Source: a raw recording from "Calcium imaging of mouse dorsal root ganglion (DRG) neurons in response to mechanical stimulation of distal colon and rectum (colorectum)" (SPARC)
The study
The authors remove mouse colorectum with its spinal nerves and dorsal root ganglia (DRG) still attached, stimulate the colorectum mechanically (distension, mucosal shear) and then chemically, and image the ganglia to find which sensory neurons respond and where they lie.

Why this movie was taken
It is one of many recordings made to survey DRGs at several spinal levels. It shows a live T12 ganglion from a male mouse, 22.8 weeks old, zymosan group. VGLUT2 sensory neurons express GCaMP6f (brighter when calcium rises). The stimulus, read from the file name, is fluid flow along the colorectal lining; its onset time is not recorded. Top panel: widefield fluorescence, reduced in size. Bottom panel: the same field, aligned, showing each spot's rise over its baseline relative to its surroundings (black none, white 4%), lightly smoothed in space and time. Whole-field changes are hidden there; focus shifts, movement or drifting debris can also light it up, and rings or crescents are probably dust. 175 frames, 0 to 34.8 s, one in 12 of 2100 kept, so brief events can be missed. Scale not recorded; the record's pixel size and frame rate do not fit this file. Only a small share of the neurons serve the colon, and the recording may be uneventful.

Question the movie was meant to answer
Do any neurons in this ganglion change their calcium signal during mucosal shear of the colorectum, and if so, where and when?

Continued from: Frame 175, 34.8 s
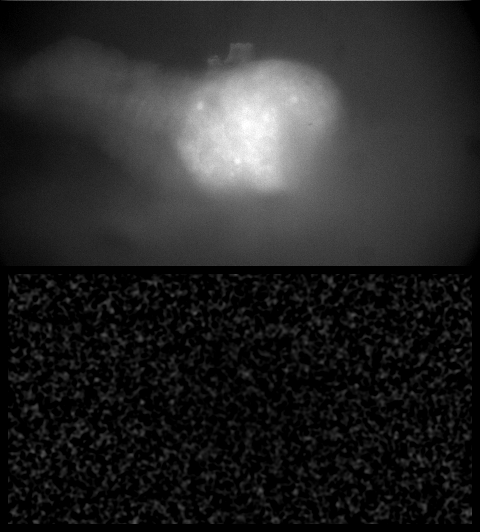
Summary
This T12 ganglion houses sensory neurons that carry signals from the body to the spinal cord. When spikes reach a soma, calcium enters and GCaMP6f brightens. Pumps and exchangers then restore rest. Most of the ganglion stayed quiet, and activity came from a few separate somata. A marginal neuron was already active at 0.0 s, fell quiet by 3.6 s and did not fire again. Its early partner, about three soma widths away, joined by 1.0 s and fired again near 6.5, 11.2 and 34.0 s. A flank neuron, some ten soma widths along the margin, fired from 5.0 to about 8 s. A deeper neuron rose from 6.8 s, peaked near 8.6 s, held a plateau from about 10.0 to 11.8 s, then gave smaller episodes peaking at 14.0, 15.4, 17.2, 19.4 and 22.6 s. A blurred neuron at the free edge fired briefly at 23.4 and 30.4 s, and a new soma beyond the deeper one at 34.4 s. The spike patterns are inferred, not recorded.

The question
Partly. Some neurons do change their calcium signal: the marginal cell (clearest at 0.0 s), its partner (1.2 s), the flank cell (7.0 s), the deeper neuron (8.6 s) and the late cell (34.4 s). The edge cell is probable because it returned in the same place. The far-lobe patch (4.0 to 6.4 s) and the weak spot by the bright cell (11.8 to 17.8 s) may be blurred neurons; tissue movement does not explain them. Whether shear caused any of this is not answered: flow onset is unknown, activity precedes the first frame, and no unstimulated baseline is identified. Two things argue against a shear-specific response. The deeper neuron is also active in the three other recordings of this ganglion examined, one of shear and two probably of distension, and is already raised at their first frames. An L6 ganglion recorded during shear showed dozens of active somata. Tracing finds few distal-colon neurons in T12, more from the proximal colon (PMC11263295), so some cells here may serve other tissue.

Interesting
1. The deeper neuron passed from a sustained plateau to smaller episodes whose spacing lengthened from 1.4 to 3.2 s. This could be an ending adapting to continued flow, or bursting generated at the soma that runs down. I am fairly sure of the pattern and unsure of the cause. Repeated, time-stamped flow trials, with and without nerve conduction block, would separate these.

2. Four of the active somata lie within about six soma widths of one another. They could share a target or be coupled through satellite glia, though they mostly fire at different times, the flank and edge cells lie well outside the group, and so few cells may cluster by chance. My confidence is low. Correlating all 2100 frames, tracing the cells from the colon and blocking gap junctions would test it.

3. The marginal neuron fires beside a brighter soma that shows no convincing rise. Brightness may therefore reflect indicator content or resting calcium more than recent firing. I am moderately sure, because haze and focus also matter. Depolarising all cells with potassium at the end, then calibrating the indicator with ionomycin, would show whether bright, silent cells can respond.

